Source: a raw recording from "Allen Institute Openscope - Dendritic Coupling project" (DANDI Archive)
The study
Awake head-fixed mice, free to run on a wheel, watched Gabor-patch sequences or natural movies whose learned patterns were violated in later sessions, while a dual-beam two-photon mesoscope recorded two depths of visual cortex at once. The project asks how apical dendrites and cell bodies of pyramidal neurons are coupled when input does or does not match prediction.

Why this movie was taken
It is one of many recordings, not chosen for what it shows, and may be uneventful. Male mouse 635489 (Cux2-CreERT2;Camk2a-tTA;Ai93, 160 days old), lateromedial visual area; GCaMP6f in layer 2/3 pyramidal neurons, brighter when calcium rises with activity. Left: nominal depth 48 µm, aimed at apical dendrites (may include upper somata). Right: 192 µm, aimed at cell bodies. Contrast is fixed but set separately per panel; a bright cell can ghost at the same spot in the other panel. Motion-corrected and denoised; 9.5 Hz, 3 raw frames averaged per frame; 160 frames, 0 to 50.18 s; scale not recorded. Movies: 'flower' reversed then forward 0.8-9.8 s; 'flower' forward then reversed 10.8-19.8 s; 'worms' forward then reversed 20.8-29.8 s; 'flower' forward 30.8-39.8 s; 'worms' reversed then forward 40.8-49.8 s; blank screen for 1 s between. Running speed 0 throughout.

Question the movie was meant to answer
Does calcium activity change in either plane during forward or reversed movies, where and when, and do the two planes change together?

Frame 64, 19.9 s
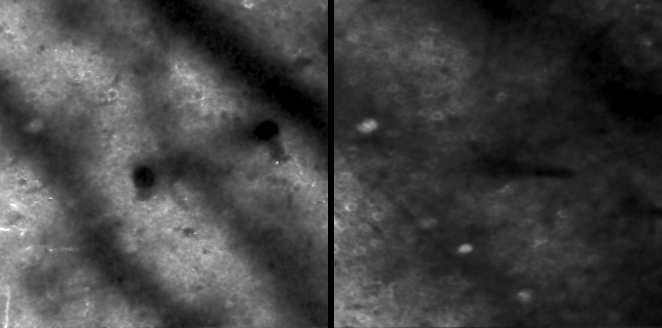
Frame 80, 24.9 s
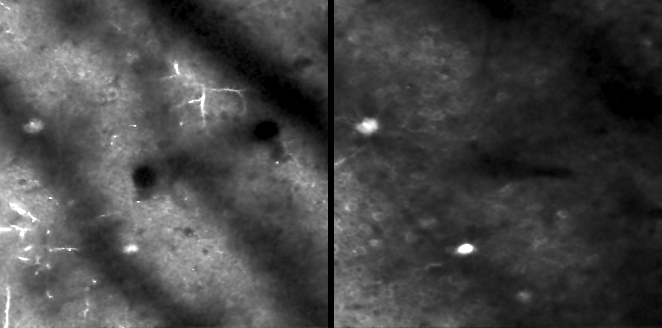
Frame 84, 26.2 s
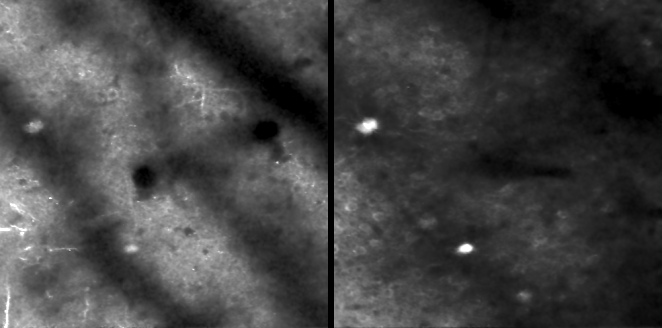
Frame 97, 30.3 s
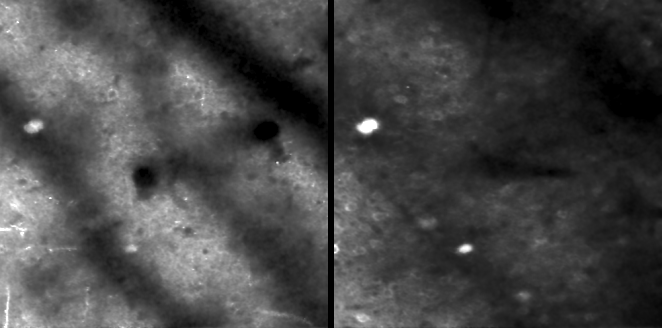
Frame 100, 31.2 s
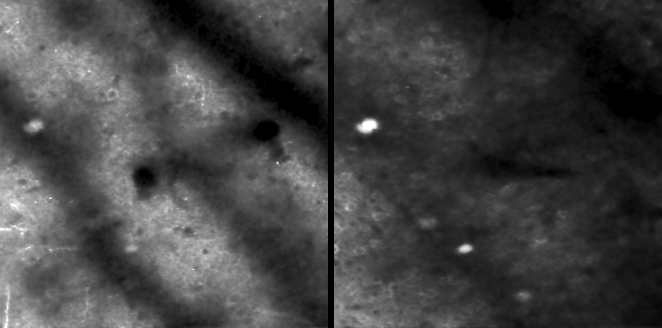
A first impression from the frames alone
Three flashes of one shallow structure fall at the same delay, about 8 s, after film onset. The notes record its flashes at 18.9, 38.8 and 48.9 s. These are 8.1, 8.0 and 8.1 s after film onsets at 10.8, 30.8 and 40.8 s, within about one 0.32 s frame of each other. The notes never compared these phases. The three clips differ at that moment (flower probably reversed, flower forward, worms probably forward), so one shared image is an unlikely cause. Elapsed time, such as expectation of the film's end, or a common luminance or motion feature could drive it. No flash was noted at the matching time in clips 1 and 3, though other deep somata clustered at 8.5 s and the ensemble fired near 29.0 s. With three events and many structures inspected afterwards, chance is a serious alternative.

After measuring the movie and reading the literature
One neuron's three largest flashes align by film time
A single nerve cell near the surface of mouse visual cortex flashed about 8 seconds into three of five film clips, but it missed the other two and flashed once at another time, so chance or an ordinary response to the films explains it at least as well as any sense of elapsed time.

The decisive tests could not be run: this cell's other trials, the film frames and the pupil are not available. What follows rests on one cell in five clips.

SEEN. The structure at the upper field edge is a cell body, visible as a ring or disc when it brightens, so probably an upper layer 2/3 neuron rather than a dendrite. Its three largest calcium events peak 8.14, 8.02 and 8.12 s after the starts of three of the five films, each with its half-rise at 7.81 s. Frames last 0.32 s, so the finer agreement means nothing. The first reader's timing is right. The events share one footprint (correlations 0.85-0.91), occur without lateral motion and are not ghosts of the deep plane. An axial proxy is mixed and does not fully exclude focus change.

AGAINST a fixed delay: a fourth event comes 4.9 s into the fourth film, and the cell misses films one and three. A ring-shaped soma at its registered position was active the day before on a blank screen; that it is the same cell is inferred from position and shape.

CHANCE. Alone, such a cell would align three events in different clips about 0.6% of the time. Allowing for all regions, this recording would contain at least one such triple with probability 0.15, or 0.07 and 0.035 when only stronger events count; over four film recordings 0.25, 0.12 and 0.057. No region in the three other film recordings shows one. Events of all cells are not concentrated near 8 s (16 of 193, 17.4 expected).

AGAINST CHANCE. Nearby neuropil rises at the same phase in four of five clips, including one without a flash. In the shallow plane 9 of 34 regions are locked to the film cycle, against 3-6% for sham cycles in the same movie. I therefore lowered chance to about 50% and raised ordinary visual drive to about 33%. Cause is untested.

Known work already describes sparse responses at fixed movie times in mouse visual cortex (PMC8397750; PMC10619982), with identical clips. What would be new is a response tied to time and not content; related timing work read here concerns intervals of 2.5 s or less (PMC13496207). I give that 6%. No paper from this dataset was found. The excerpt is five clips of a recording about 66 minutes long, and the remaining trials, with film luminance and pupil traces, would settle it.

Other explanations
1. Visual drive: different images or a shared feature (luminance, motion) just before 8 s, acting on this patch of cortex. About 33%. FOR: left-plane clip-locking above sham, 9 of 34 regions; local neuropil rise in 4 of 5 clips; two of the three flash clips are 'flower'; the global signal is weakly clip-locked (p 0.04 left, 0.026 right). AGAINST: the cell misses clips 1 (also flower) and 3; the right plane's 14% is not above its own sham (10-14%); no enrichment of events at 8 s. UNTESTED: film frames, luminance and reversal times are not available here.
2. Arousal, pupil or body movement tied to the film cycle. About 7%. FOR: weak cycle-locked global signal here and in other2. AGAINST: running zero; global z at the three peak frames only -0.8 to 1.0; absent in other6 and other3. UNTESTED: pupil, face.
3. Elapsed time or expectation of film end. About 6%. FOR: the clips differ by name or direction. AGAINST: 2 of 5 clips missed, one event off phase, no population peak, 0 of 3 other recordings. UNTESTED: content-matched trials, films of other lengths.
4. Focus change, motion or crosstalk. About 4%. Lateral motion and ghosting are argued against; the axial proxy is mixed.

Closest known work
Nearest: PMC8397750 (opened, passages). Mouse V1 L2/3 neurons answer a repeated natural movie in sparse episodes precise in time but unstable in gain. Same: brief events at a fixed movie time with variable size. Differs: one identical clip, V1, many trials. Left as new: only that the clips here are nominally different, in LM, for one cell in three clips.
PMC10619982 (opened, passages): visual and hippocampal neurons of immobile mice have movie-fields; visual-cortical selectivity survives a fixed scrambled order. Differs: identical repeats.
PMC13496207 (opened, passages): visual and parietal neurons carry elapsed time over intervals of 0.5-2.5 s without prediction. Differs: shorter intervals, ramps rather than a flash at 8 s.
PMC10849505 (opened, passages): V1 L2/3 activity rises when an expected element is omitted. Differs: trained ordered sequences.
PMC10860604 (opened, passages): somata versus dendrites under pattern violations; no movie-phase result in the passages read.

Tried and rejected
Deep-plane ghost: traces do not match. Lateral motion: at most about 0.1 px. Population burst near 8 s: no enrichment. Fold-correlation test: first suspected of rejecting too often; sham cycles show 6-14% in Gabor recordings and, in this movie, 3-6% (left) and 10-14% (right), so only the left-plane excess here is credited. On that measure the target (r about 0.42, p about 0.005) ranks 9th of 366 regions across four recordings. One motion script failed in a check and was rerun in a check.
RAW DATA HANDLING: three raw frames are averaged per frame, so agreement finer than 0.32 s is not meaningful. The authors' denoising may reshape transients but is unlikely to place local ones at film phases (inference). The excerpt, five clips from a recording of about 66 min (37,409 frames at 9.51 Hz), could by itself have produced the apparent locking by selection.

